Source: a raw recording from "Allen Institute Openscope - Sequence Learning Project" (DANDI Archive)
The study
Head-fixed mice on a running wheel passively watch three 2 s greyscale natural movie clips (A, B, C) while multi-plane two-photon imaging covers four visual cortical areas at two depths each. Random-order sessions come before and after training on the fixed sequence A-B-C. The study asks whether cortical neurons come to predict a learned sequence, and whether this is common to several areas.

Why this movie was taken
It is a random-order session with grey screens, after 5 recorded training sessions, 68 min in. Awake female mouse 703102, 149 days old, Cux2-CreERT2;Camk2a-tTA;Ai93(TITL-GCaMP6f); GCaMP6f in upper-layer excitatory neurons brightens when a cell fires. Posteromedial visual cortex (PM), one plane 171 um deep. Left: fluorescence, fixed contrast. Right: dF/F against each pixel's median in this clip, 0% black to +37% white; flickering speckle is noise. 142 frames, 0 to 59.32 s, about 0.42 s apart (4 raw frames averaged); 1.19 µm pixels. Stimuli change every 2 s (A at 22.8, 54.9 and 56.9 s); running speed 0 throughout. Motion-corrected by the authors, cropped, shrunk and smoothed; bleaching uncorrected. Brief events and steady activity may be hidden.

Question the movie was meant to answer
Which cells, if any, change fluorescence, when, and is there any relation to the clips or grey screen?

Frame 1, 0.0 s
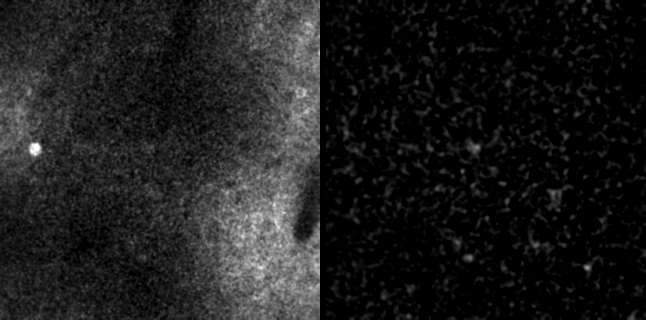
This is layer 2/3 of the posteromedial visual area (PM) in an awake, stationary mouse. Its excitatory neurons carry GCaMP6f, while their dendrites and axons form a glowing neuropil between the cell bodies. Spikes open voltage-gated calcium channels. Calcium then binds the indicator, which brightens within tens of milliseconds and fades over several hundred, so a brief burst should span only a frame or two here. Single spikes are easily missed in population imaging of this mouse line [PMC8060029], so a dark cell is not proven silent. PM receives visual input from primary visual cortex and thalamus, along with feedback. The experiment asks whether training on A-B-C leaves predictive activity, and random order provides the comparison, because the next clip cannot be reliably anticipated.

Clip C has been on for 1.2 s and the population is mostly quiet. A few somata along the edge of the field nearest the vessel appear as rings, as expected when GCaMP stays in the cytoplasm and out of the nucleus. One compact, filled body on the opposite side is very bright but has almost no dF/F signal, so it is near its usual level; it may be overfilled with indicator or unhealthy rather than firing now. The dark elongated gap is probably a blood vessel, and vessels above may shade the dim central tissue. One faint, soma-sized patch there is raised in both fluorescence and dF/F, so it is probably a weakly active cell.

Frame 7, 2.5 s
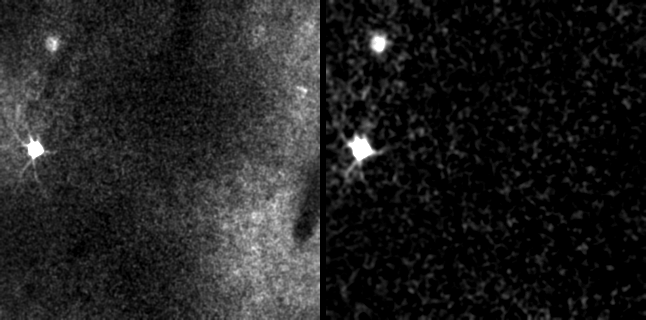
Three neurons fire in turn on a blank grey screen, which replaced clip C at 0.8 s, while most of the population stays quiet. A neuropil cell glows faintly just as C ends. A small central cell then brightens at 1.3-1.7 s and has nearly faded by 2.1 s, consistent with a brief burst. The very bright cell rises at 1.7 s, partly decays at 2.1 s, then surges at 2.5 s, so it probably fired two bursts. Its proximal dendrites now stand out, probably because back-propagating spikes opened calcium channels along them. A third cell joins at 2.1 s, with thin streaks beside it that may be its own dendrites, and strengthens by 2.5 s; near-coincidence could reflect shared input but does not show a connection.

My suggestion that the bright cell might be unhealthy now looks wrong: it responds strongly from a high baseline. The earlier faint patch did not persist and lies beside, not on, the central cell.

These bursts begin 0.5-1.3 s after the clip gave way to grey, so no clip image is driving them directly. A delayed off response, release from clip-driven inhibition, or spontaneous firing could explain them, and one occurrence cannot choose.

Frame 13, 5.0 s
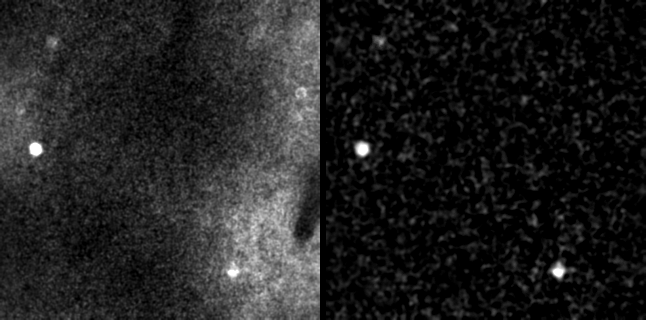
The two strongly active neurons are now recovering on the grey screen as they clear calcium, at different rates in different compartments. The very bright cell's dendrites fade within about 1 s and are no longer distinct by 3.4-3.8 s, while its soma is still well above baseline at 5.0 s. Thin dendrites have more membrane per volume and probably extrude calcium faster, although their weaker signal also sinks into noise sooner. The soma's long tail suggests a large calcium load or continued firing; display saturation hides its early decline. The third cell dims gradually, leaving a faint residue. My earlier expectation of one or two frames therefore fits only small bursts.

A second grey period begins at 2.8 s without any new large burst. At 4.6 s a small site near the edge of the brighter neuropil becomes active and is gone by 5.0 s, when a separate neuropil cell fires strongly. Clip C starts at 4.8 s, so the first site fires just before it, at the end of grey, and the neuropil cell fires about 0.2 s into it. That timing would suit a fast onset response, but one coincidence cannot establish a link.

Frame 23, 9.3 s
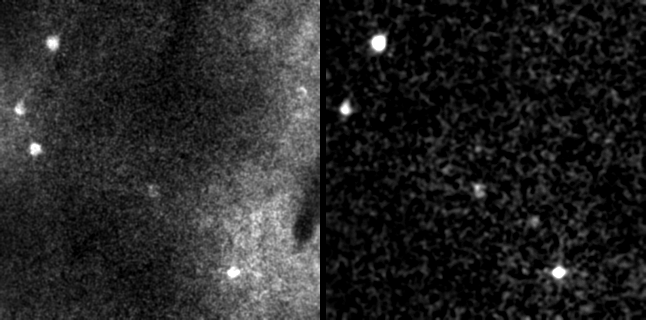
Clip C drives one small set of neurons, a grey screen recalls another, and the next C begins to bring the first set back. The neuropil cell stays bright at 5.5 s, 0.7 s into C, when a ring-shaped central cell, its smaller neighbour and a cell at the field's edge are active too. They dim over roughly the next second as calcium clears. A second neuropil cell lights up as C ends, at 6.7 s, and by 7.2 s the population is nearly silent. The very bright cell, still clearing calcium, reaches dF/F background by about 8.0 s.

After grey returns at 6.8 s, the neuron that held the faint residue fires from 7.6 s and saturates at 8.0 s. Streaks from its soma are probably dendrites invaded by back-propagating spikes. They weaken by 8.4 s and are lost by 8.8 s while the soma stays saturated, which supports faster dendritic clearance. A cell near the very bright one joins at 8.8 s, just as C returns and so too early to answer it.

At 9.3 s, 0.5 s into this second C, the neuropil and central cells reactivate. Both were silent on the intervening grey, which favours a response to C over chance, although two repeats are few.

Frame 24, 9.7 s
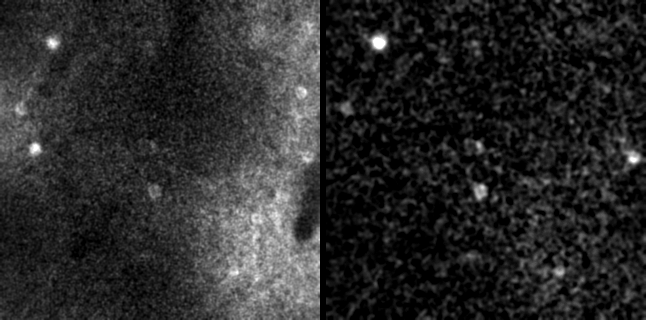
Clip C is now 0.9 s old, and activity moves from one responsive cell to the next within it. The neuropil cell and the cell beside the very bright neuron have dropped from strong to faint dF/F, while the central cell has strengthened into a clear ring, its smaller neighbour has appeared and a neuron at the field's edge, next to the vessel, has become active. The neuron that fired on grey stays saturated, probably because of its large calcium load.

The order repeats the first C: the neuropil cell led there too, the central pair was prominent about 0.7 s into the clip, and the vessel-side cell glowed weakly at 1.1 s. Each cell probably answers a different moment of C, so the repeat makes chance less likely.

The neuropil also brightens across the field, by about 13% in its bright region, most simply because visual input excites many axons and dendrites at once. In mouse primary visual cortex, neuropil responses to visual stimuli are more reliable than those of neighbouring cells [PMC5519560]. Tissue over the dark vessel brightens less, so out-of-focus or stray light may add a part.

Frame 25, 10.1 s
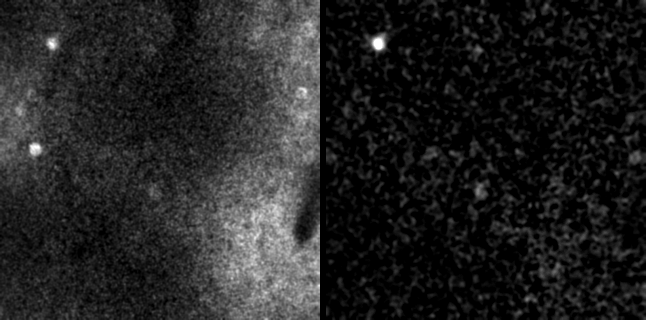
The cells that answered clip C fall quiet together, 1.3 s after its onset. The edge cell beside the vessel drops from strong to faint dF/F in one frame, the central cell fades to a weak residue, and the neuropil cell and the cell near the very bright neuron sink almost into background. The diffuse neuropil rise shrinks with them, from about 13% to 8%. Brief bursts followed by calcium clearance would do this, so the drive from C has probably ended or weakened for these cells.

The neuron that fired on the preceding grey screen still saturates in dF/F, but its raw fluorescence has fallen steadily since 8.4 s, and no dendrites stand out beside it. It is therefore more likely clearing a large calcium load than still firing, and nothing suggests that C excites it.

The quieting occurs within the clip rather than at its end, as expected if the neurons follow particular moments of the movie; adaptation to the clip could also contribute. The edge cell's single strong event is not enough to show tuning.

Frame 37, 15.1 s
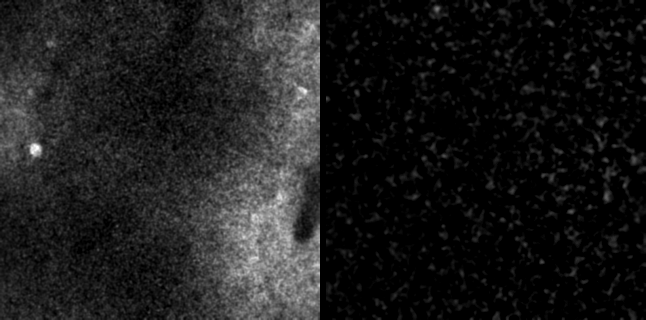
Two presentations of clip B, at 10.8 and 12.8 s, recruit a small set of neurons that differs from the C set. The neuron that fired on grey leaves saturation by 10.9 s and is lost in the noise by about 14.3 s, a slow tail that reflects its large load. As C gives way to B, at 10.9 s, a cell near the very bright neuron saturates and the second neuropil cell glows again; both fall at the very end of C and are probably late answers to it.

During the first B, a cell at the border of the bright neuropil fires at 11.8 s and a neuron near the vessel fires strongly at 12.6 s, alongside a smaller neighbour. During the second, the edge-ring neuron fires at 13.0 s, the border cell at 13.9 s and the near-vessel neuron more weakly at 14.7 s. The border cell thus responds 1.0-1.1 s into both presentations and the near-vessel neuron 1.8-1.9 s into both, so each appears tied to its own moment of the clip.

By 15.1 s, just after grey returns, these responses have almost disappeared. The weaker repeat near the vessel could reflect adaptation or ordinary trial-to-trial variability.

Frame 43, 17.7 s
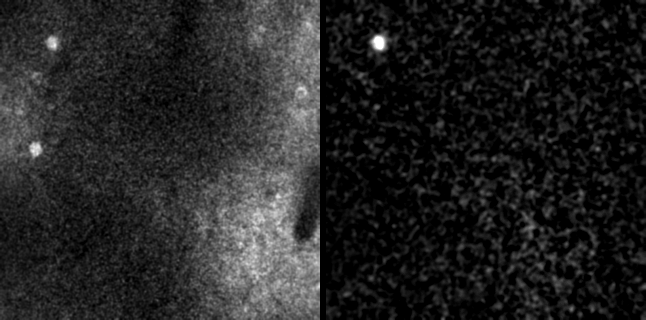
After more than a second of quiet on the grey screen, the neuron that fired on the two earlier grey periods begins another strong burst. Its soma rises at 16.4 s, 1.6 s into grey, and saturates at 16.8 s, just as clip B appears. Faint streaks beside it at 16.8 s, weaker at 17.2 s and then lost, may be dendrites carrying back-propagating spikes. Although dF/F stays saturated through 17.7 s, raw fluorescence is already falling after 16.8 s, so the neuron is probably clearing a large calcium load rather than sustaining its firing under B.

This is its third burst and all three began on grey, 0.8-1.6 s after onset. Release from inhibition recruited by the clips, a delayed off response or a signal tied to stimulus absence could each produce that; a single neuron's calcium does not tell them apart.

A small site near the field's edge is active at 17.2 s only. By 17.7 s, 0.9 s into B, the neuropil brightens diffusely, as it did after C began, which fits summed visual input although stray light from the clip remains possible.

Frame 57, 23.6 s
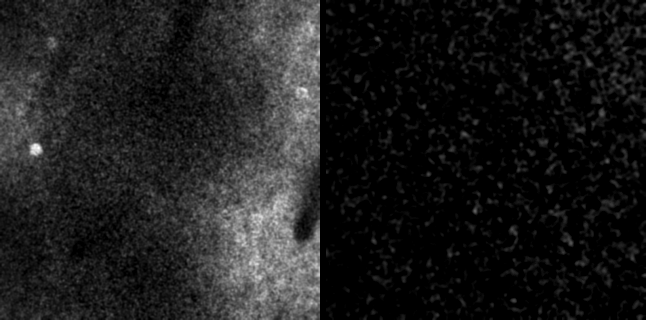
The grey-active neuron fires again on the next grey screen, and clip C then calls back its own cells. The neuron dims through clip B, with a weak response from the border cell at 18.1 s, 1.3 s into B. It rebounds abruptly at 19.4 s, 0.6 s after grey begins, then fades through C and is lost by about 22.7 s. Its rises therefore follow grey, while its long decay merely overlaps the clips.

At 20.6 s, late in grey, a narrow, elongated site lights up in the bright neuropil, more like a dendritic segment than a whole soma. C starts at 20.8 s, and at 21.5 s, 0.7 s in, the same central ring cell and small neighbour that answered both earlier Cs fire together, with a diffuse neuropil rise of about 11%. Other cells follow within C: two near the bright neuropil's edge at 21.9 s, one above the very bright neuron at 22.3 s, then another beside it at 22.7 s with the second neuropil cell. The last two match their timing at the end of the previous C.

A begins at 22.8 s, just after these late-C signals rise, so it cannot have caused them. By 23.6 s, 0.8 s into A, no cell is visibly active; one presentation cannot show that A is ineffective.

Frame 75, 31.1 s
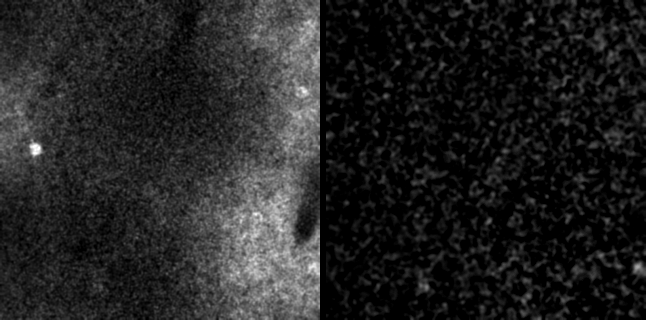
The population is sparse as A ends and C runs, then almost silent through a grey screen. At 24.8 s, the last moment of A, a cell beside the edge ring appears weakly in both fluorescence and dF/F, and it glows faintly again at 26.5 s, 1.6 s into C. Other weak sites light up at 25.2 and 26.1 s within C. The clearest event comes at 26.9 s, as C ends, when the second neuropil cell brightens at the same late moment as in earlier presentations.

The central ring pair stays dark throughout this C, although it fired in the previous three. Its response is therefore not obligatory: clip A, rather than grey, came just before, so adaptation, history or trial-to-trial variability could explain the failure. The grey-active neuron is likewise silent on the grey from 26.9 s, so grey does not always trigger it.

During B, from 28.9 s, the border cell may respond weakly near 29.9 s, and a site at the vessel-side edge rises from 30.7 s, before C returns at 30.9 s. The diffuse rise at 31.1 s, 0.3 s into C, fits incoming visual drive to neuropil. Small bursts may still go undetected.

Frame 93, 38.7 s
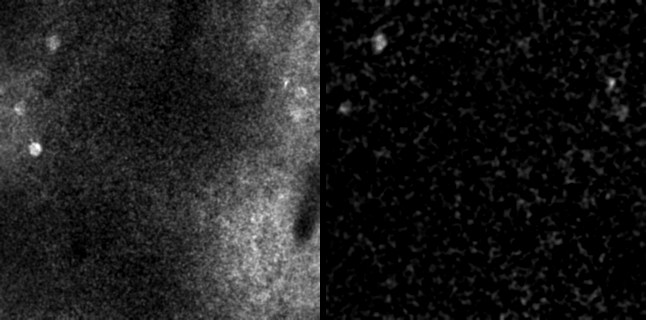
Clip C, clip B and grey each recruit cells in turn, separated by near-silence. A small cell on the very bright neuron's side surges at 31.6 s, 0.7 s into C, and decays through 32.4 s, when the edge-ring neuron fires with a clear dF/F ring. At 32.8 s, as C ends, the cell beside the very bright neuron and the second neuropil cell appear at the same late moment as in earlier Cs. The central ring pair again stays dark, this time after B.

Grey from 32.9 s is almost silent. In the next B, at 35.8 s, the border cell fires 0.9 s in, with another cell on the very bright neuron's side. A patchy rise spreads across the central tissue at 36.2 s, 1.3 s into the clip; summed input to neuropil could produce it, although noise and stray light contribute at this dim level.

The grey-active neuron returns at 38.3 s, 1.4 s into the following grey period. By 38.7 s weaker sites are active nearby and beside the edge ring. That is its fifth burst to begin on grey, so a clip onset cannot be the trigger, and its companions hint that grey recruits a small group.

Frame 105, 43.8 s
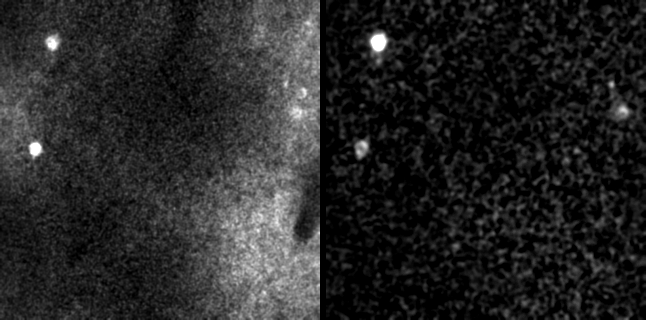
Clip C drives the central pair, then a long grey stretch recalls the group seen on the previous grey. C starts at 38.9 s; the central ring cell and its smaller neighbour fire strongly at 39.5 s, 0.6 s in, and are silent by 40.4 s. This is their fourth response, again to a C that follows grey.

Grey begins at 40.9 s and continues through 43.8 s. A cell near the vessel fires at 41.7 s and fades through 42.1 s. The grey-active neuron starts at 42.5 s, 1.6 s into grey, and by 42.9 s it saturates, with streaks that are probably dendrites carrying back-propagating spikes. The same two sites beside the edge ring light up from 42.5 s and peak at 42.9 s, one narrow enough to be a dendrite. By 43.8 s they have faded, while the grey-active soma remains saturated and the very bright neuron shows a modest new rise.

The group therefore appears late in two separate grey periods, 1.4-1.8 s after their onset. Shared off-driven or disinhibited input would recruit the cells together, as could spontaneous population activity that the clips normally suppress; two occurrences cannot separate these.

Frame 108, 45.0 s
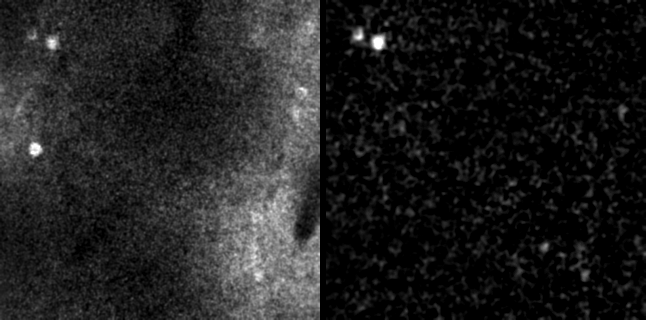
Firing passes to other neurons on the continuing grey screen while the grey-active neuron works through a long calcium load. That soma's dF/F stays saturated, but its raw fluorescence falls from 43.8 to 45.0 s, so it is probably clearing calcium with its peak hidden by the display limit. The very bright neuron's modest rise has halved by 44.2 s and is gone by 45.0 s, suggesting only a few spikes.

At 44.2 s the vessel cell that fired at 41.7 s fires strongly again, halves by 44.6 s and is silent by 45.0 s, a typical brief burst. A tapered site deeper in the bright neuropil, perhaps a soma with its dendrite, lights up with it; a second site nearby follows at 44.6 s, and both then fade. Next to the grey-active soma, a small neighbour climbs from a trace at 44.2 s to clear activity by 44.6-45.0 s.

The screen simply stays grey when a new grey period starts at 44.8 s, so no visual change drives these cells. Both bursts of the vessel cell fall on grey, as the grey-active neuron's do, but two events make its preference only suggestive.

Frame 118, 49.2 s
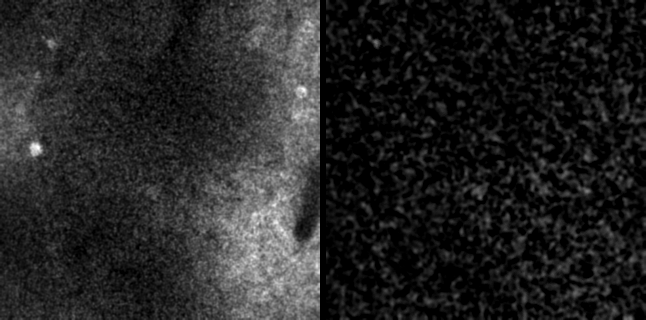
The grey-active neuron finally clears its long calcium load, and clip B then activates cells at their usual moments. The soma has left saturation by 45.9 s, holds nearly steady through 46.3 s, then weakens at 47.1 s and is only a trace from 48.0 s. A little renewed spiking on the last grey period could explain the brief plateau, although noise could too. Its smaller neighbour is already silent by 45.9 s, as expected after a short burst.

B begins at 46.9 s. The edge-ring neuron fires at 47.1 s, about 0.2 s in, the same delay as its burst in an earlier B at 13.0 s, and has almost faded by 47.5 s. At 48.0 s the border cell brightens modestly, 1.1 s into B, where it has fired in most previous presentations; its low amplitude would pass for noise if the moment did not repeat. Weaker sites at 48.4-48.8 s have no such history and are less secure.

The edge-ring neuron also fired late in one C, so it probably responds to features shared by two clips rather than to one alone. At 49.2 s, 0.3 s into the next C, the neuropil rises diffusely, as it has after other C onsets.

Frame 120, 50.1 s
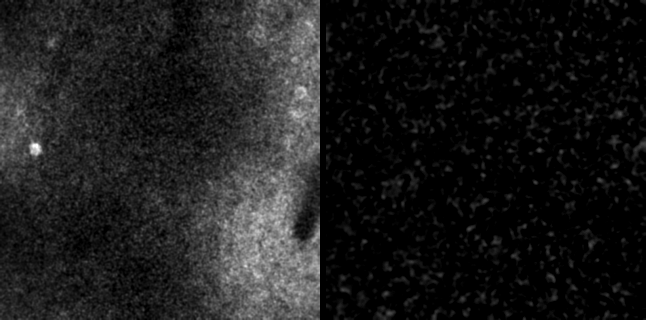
Clip C recruits few visible cells this time, and the population quietens within it. The central ring pair stays dark through its usual moment, 0.5-0.9 s after onset, as in the two other Cs that directly followed another clip rather than grey. Recent visual input could have adapted these cells or their inputs, although ordinary variability remains possible. At 49.6 s, 0.7 s into C, a compact site in the bright neuropil rises above the speckle and is back at background by 50.1 s. It could be a small soma or a piece of dendrite carrying a few spikes, since a light calcium load would clear that fast, but it appears in only one frame.

The diffuse dF/F elevation at 49.2 s, shortly after C began, halves by 49.6 s and is gone by 50.1 s. Summed activity in axons and dendrites would subside like this after an onset volley, so the neuropil can respond to C even when the central cells do not.

Quiet returns about 1.2 s into C and therefore well before the clip ends.

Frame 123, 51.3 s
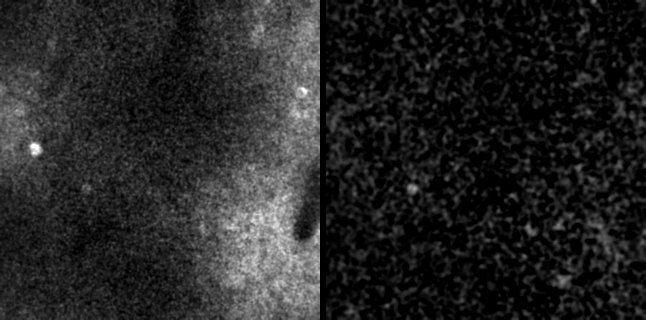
The edge-ring neuron ends the lull with another burst late in clip C. By 50.5 s, 1.6 s after C began, its dF/F is a bright ring around a dark nucleus, as expected of cytoplasmic GCaMP. It fades by 50.9 s and is nearly lost at 51.3 s, so the calcium load was probably modest. A compact neighbour and a weaker site farther along fire at 50.5 s too, and the neighbour is gone a frame later.

The delay matches the edge neuron's 1.5 s burst in C at 32.4 s, and the compact neighbour also glowed 1.6 s into an earlier C. With its two bursts 0.2 s into B, the edge neuron now has a repeated moment in each clip, as expected if a similar visual feature appears early in B and late in C. It missed most other presentations, so the response is unreliable.

B replaces C at 50.9 s. At 51.3 s, 0.4 s in, a small soma on the very bright neuron's side becomes active, while a diffuse rise of about 8% spreads through the bright neuropil. That rise is much larger there than over the vessel, which favours real input to axons and dendrites over stray light.

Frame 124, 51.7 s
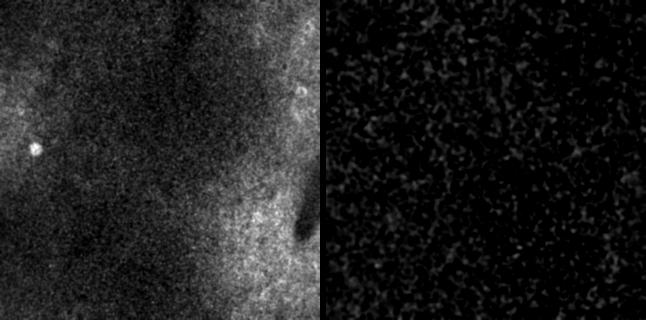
The population drops back into near-silence within one frame, 0.8 s into clip B. The small soma on the very bright neuron's side, active at 51.3 s, is now lost in both fluorescence and dF/F, so it probably fired only a few spikes and cleared a light calcium load. The compact sites in the bright neuropil vanish too, and no other cell takes over.

The diffuse neuropil rise also collapses, leaving that tissue at or slightly below its baseline. Input to axons and dendrites can end this abruptly when a brief volley follows clip onset and then stops. It was still raised 0.9 s into an earlier B, however, so either the response varies between repeats or other fluctuations add to it.

The quieting falls within B and does not mark its end. Nothing yet suggests that this presentation will drive the cells active in earlier Bs, but their usual moments, about 1 s and 1.8 s after onset, have not arrived.

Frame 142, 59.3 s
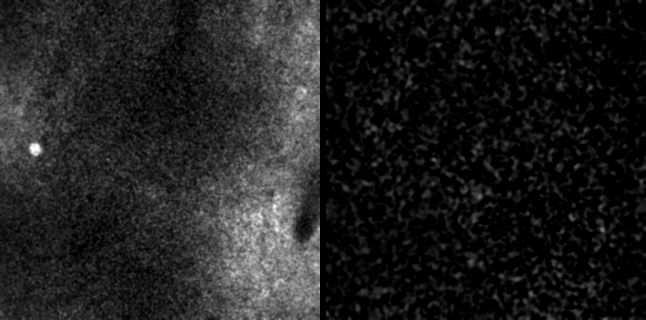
Clip C brings back its central cells once more, and A recruits only late or isolated ones before the recording ends. Late in B, at 52.6 s, a ring in the bright neuropil fires 1.7 s into the clip, as it did weakly in the previous B, but the border cell is missing. C starts at 52.9 s. At 53.4 s, 0.5 s in, the central ring cell and its small neighbour fire, with a cell at the vessel-side edge. A neighbour of the edge ring follows at 54.3-54.7 s, and the late neuropil cell glows at 54.7 s. The sequence of delays again resembles earlier Cs, though C now follows B.

A runs from 54.9 s and again from 56.9 s. A cell near the very bright neuron fires at 55.5 s, and a two-lobed cell on that side at 57.2 s, each in only one A. The edge ring's neighbour glows at 56.8 s, 1.9 s into the first A, beside a tapered site by the vessel, and again weakly at 58.5-58.9 s, late in the second. It had appeared late in the first A of the recording too, so it may answer the end of A.

By 59.3 s, 0.4 s into a last C, no cell is visibly active, but the central pair's moment has barely begun. B never follows A in this minute, so learned A-B-C prediction cannot be judged.

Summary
Layer 2/3 excitatory neurons of PM integrate visual, thalamic and feedback input. Their spikes admit calcium, which GCaMP6f reports. In this awake, stationary mouse most visible neurons stay quiet while a few take turns, each tied to a moment of one stimulus. Clip C fires a central ring cell and its small neighbour 0.5-0.9 s after onset (5.5, 9.3-9.7, 21.5, 39.5 and 53.4 s), and a neuropil cell as it ends. Clip B fires a cell at the border of the bright neuropil about 1 s in (11.8, 13.9, 18.1, 35.8, 48.0 s). Grey screens release large bursts from one neuron (2.1, 7.6, 16.4, 19.4, 38.3, 42.5 s), whose calcium takes seconds to clear and outlasts the screen that evoked it. The edge-ring neuron fires early in B (13.0, 47.1 s) and late in C (32.4, 50.5 s). The neuropil brightens by about 4-6% on average around 0.4-0.8 s into B and C, and not on grey. Part of the B rise is equally strong over a blood vessel, so stray or out-of-focus light may contribute.

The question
Yes for which cells, when, and a relation to the stimuli; no for sequence prediction. The central ring cell answers 5 of the 8 complete C presentations and no other stimulus, the late neuropil cell 6 of 8 Cs, and the border cell 6 of 7 Bs, if a weak response near 29.9 s is counted. Shuffling the stimulus labels gave such consistency in under 1% of cases for each, even after allowing for the choice of clip and delay. A recording of the same field a day earlier repeats it: the central cell answers 7 of 9 Cs, the late cell 8 of 9 and the border cell 3 of 3 Bs, none clearly to anything else.

All six bursts of the grey neuron begin on grey, 0.6-1.6 s after a grey onset, about a 2% chance for random timing; two other grey screens leave it silent. The day before, its rises were again confined to grey. A recruits little: only the edge ring's neighbour is active late in all three As, and it responds to some Cs too. Because B never follows A here and order is random, these responses show clip selectivity, not learned prediction.

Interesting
1. The central ring cell answered C in all four presentations that followed grey but in only one of four that followed another clip; the day before the counts were three of three and four of six. Adaptation to the preceding clip, or an effect of learned order, could explain this. I am fairly unsure, because I noticed it after the fact in few trials. Sorting every C of the session by the stimulus before it would test it.

2. One neuron fires its largest bursts on grey, and the very bright neuron's rises (1.7-2.5 and 43.8 s) also fall on grey, in both recordings. Release from clip-driven inhibition, off responses or a signal of stimulus absence could explain it. I am fairly sure of the association and unsure of the cause. Longer grey periods, luminance-matched screens and inhibitory-cell recordings would separate them.

3. Dendritic signals fade before the soma's (2.5-3.8 s and 8.0-8.8 s). Back-propagating spikes followed by faster dendritic clearance could explain this, but weak signals also sink into noise sooner. I am fairly unsure. Faster imaging of soma and dendrite together, with normalised decay fits, would test it.

